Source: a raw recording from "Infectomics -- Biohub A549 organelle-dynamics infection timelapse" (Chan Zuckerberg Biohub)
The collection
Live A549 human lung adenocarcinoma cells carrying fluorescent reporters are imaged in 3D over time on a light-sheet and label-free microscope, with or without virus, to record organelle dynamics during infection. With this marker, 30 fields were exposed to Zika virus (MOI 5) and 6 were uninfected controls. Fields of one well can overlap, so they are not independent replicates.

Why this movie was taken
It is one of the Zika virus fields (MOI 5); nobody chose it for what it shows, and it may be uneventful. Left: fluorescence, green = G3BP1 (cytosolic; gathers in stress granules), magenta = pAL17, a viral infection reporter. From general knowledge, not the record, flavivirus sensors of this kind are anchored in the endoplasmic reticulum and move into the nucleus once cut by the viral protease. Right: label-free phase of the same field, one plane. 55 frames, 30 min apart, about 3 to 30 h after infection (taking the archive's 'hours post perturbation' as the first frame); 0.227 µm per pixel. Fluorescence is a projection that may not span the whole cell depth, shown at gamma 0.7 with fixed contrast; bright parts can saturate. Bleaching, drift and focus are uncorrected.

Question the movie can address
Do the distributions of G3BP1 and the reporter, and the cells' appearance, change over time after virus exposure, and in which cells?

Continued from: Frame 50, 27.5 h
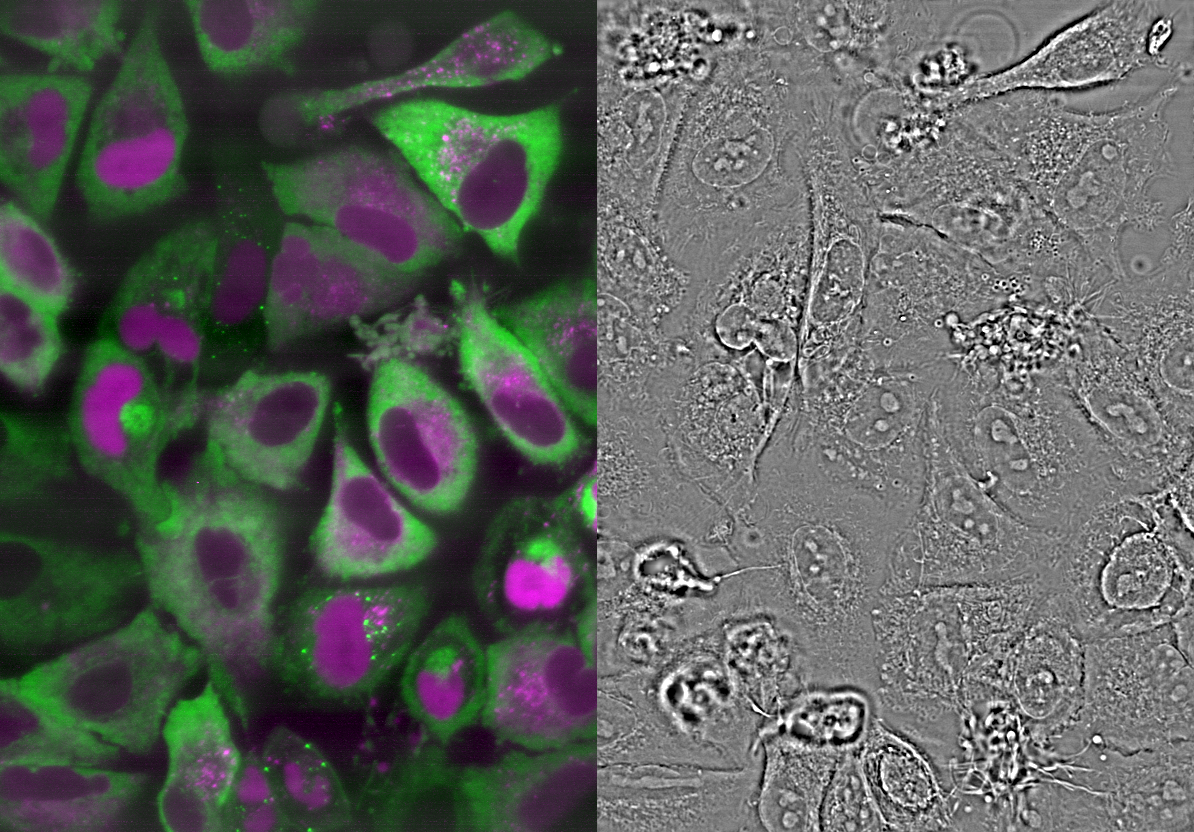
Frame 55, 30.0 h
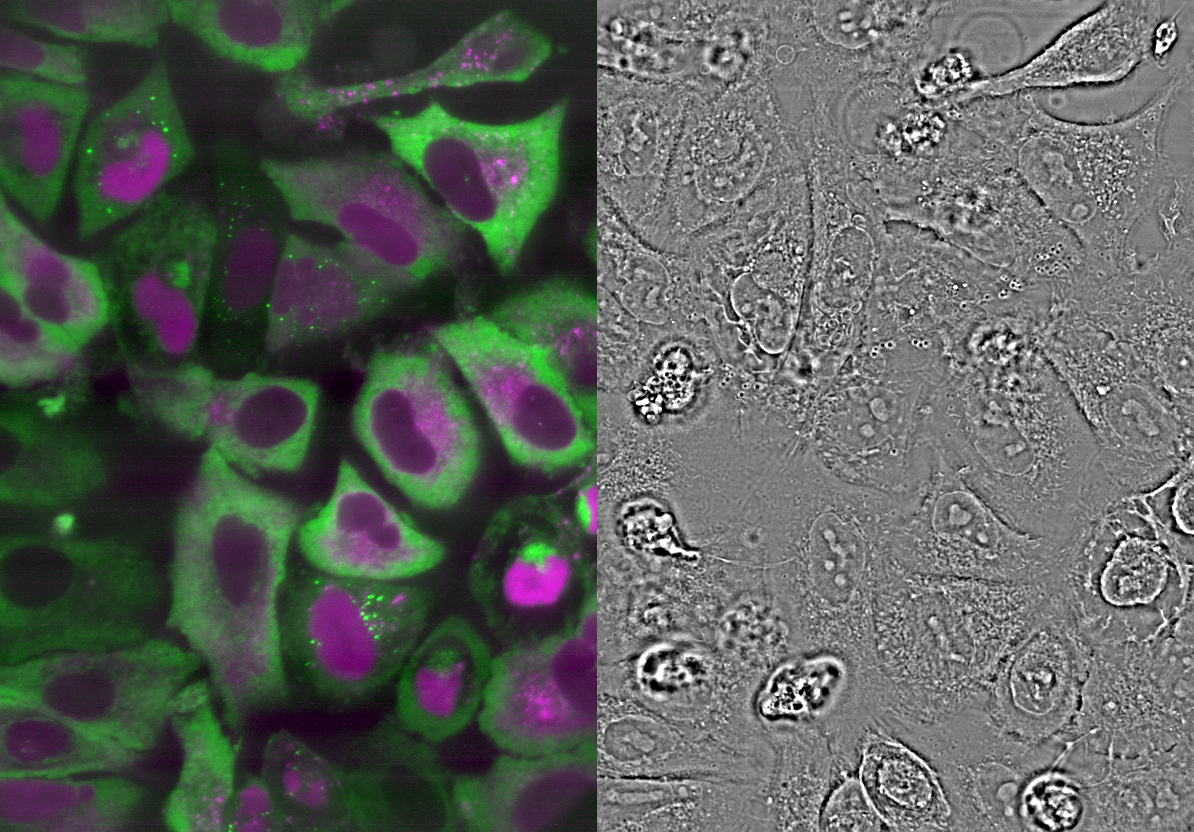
The left-hand cell that kept a G3BP1 clump beside its loaded nucleus now dies. Intact at 27.5 h, by 28.0 h it is a cluster of blebs with a small, condensed pAL17 remnant, again suggesting apoptosis. The right-hand cell in a similar state survives to 30.0 h, as does the bilobed-nucleus cell above the dead one, so a G3BP1 assembly does not set the time of death.

Granule responses still differ by cell. A left-edge dim-nucleus cell fills with G3BP1 puncta at 28.5 h and is almost clear by 29.0 h, so translation probably stalled and recovered quickly; stress from nearby death is as plausible as infection. An upper-left bright-nucleus cell forms puncta by 29.0 h and keeps them, while G3BP1 appears in its deepening nuclear notch, perhaps an early stage of the persistent assemblies seen elsewhere.

The central dim-nucleus cells remain spread with diffuse G3BP1. Across the movie, reporter release usually precedes lasting G3BP1 assemblies and death. Uninfected control fields show no comparable sequence and fill with cells, which supports a viral cause for the population; it does not prove infection in any single cell.

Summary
Zika replicates on ER membranes, where its protease should cut pAL17 and send it into the nucleus, while host sensors can stall translation or degrade RNA and gather G3BP1 into granules. At 3 h, G3BP1 was diffuse and pAL17 mainly cytoplasmic. One cell formed G3BP1 clumps from 4.0 h and had dissolved them by 6.0 h, without reporter release. Nuclei then filled gradually: almost none clearly outshone their cytoplasm at 9.0 h, about four in ten did at 12.5 h and two thirds at 15.5 h. Scattered G3BP1 puncta rose from about 12.5 h and peaked near 15.5 h; from about 17 h, lasting G3BP1 caps formed against loaded nuclei. The reporter-rich cell showed the fullest sequence: nuclear pAL17 rising from 8.5 h, puncta at 13.0 h, one large clump by 20.0 h, and blebbing apart by 25.5 h. Cells collapsed from 16.5 h onward, mostly those whose nuclei held more pAL17 than their cytoplasm. Dim-nucleus cells kept dividing, at 18.0, 18.5 and 26.0 h for example. By 30.0 h many survivors had dim nuclei and diffuse G3BP1, probably partly because bright-nucleus cells had died.

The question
Yes: both distributions and the cells' appearance change, in a majority of cells by 15.5 h but not all. Nuclear pAL17 goes from weak at 3.0 and 9.0 h to strong in many cells at 15.5 and 20.5 h, and G3BP1 assemblies accompany many of these nuclei at 20.5 and 30.0 h. Phase shows blebbed remains accumulating at 20.5 and 30.0 h. Three uninfected fields, all from one well, keep nuclei dim, show no wave of G3BP1 puncta and build up no such remains, while a Zika field from another well shows the nuclear shift, puncta and deaths. Virus exposure is therefore the likely cause. The link is looser within single cells: the earliest granules came without reporter release, some bright-nucleus cells survive, the central cells change little, reporter expression varies, and no viral RNA or protein is seen directly.

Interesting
1. Lasting G3BP1 assemblies sit in notches of pAL17-loaded nuclei (20.5, 30.0 h), unlike the scattered puncta. They could be G3BP1 recruited to perinuclear replication sites, since in other cells G3BP1 lies with Zika double-stranded RNA (PMC6613768). The pattern is clear; the meaning is a guess. Staining for double-stranded RNA, NS3 and eIF4G would test it.

2. Dim-nucleus cells divide and survive among dying neighbours, although MOI 5 should reach nearly every cell if the titre holds for A549. They may be uninfected, interferon-protected or poor at reporting cleavage; A549 do make interferon to Zika through RIG-I (PMC7349056). I am confident of the difference, not its cause. Viral RNA FISH at the endpoint, with and without a JAK inhibitor, would separate these.

3. The scattered puncta may be two things. Some cells form and clear granules within about half an hour to two hours (4.0–6.0, 28.5–29.0 h), as stress granules do. Yet A549 cells answer double-stranded RNA mainly with small, round RNase L-dependent bodies that also hold G3BP1 and, unlike stress granules, resist emetine (PMC7008361). Emetine, with PKR-knockout and RNase L-knockout cells, would tell them apart. I am moderately sure of reversibility, not of identity.

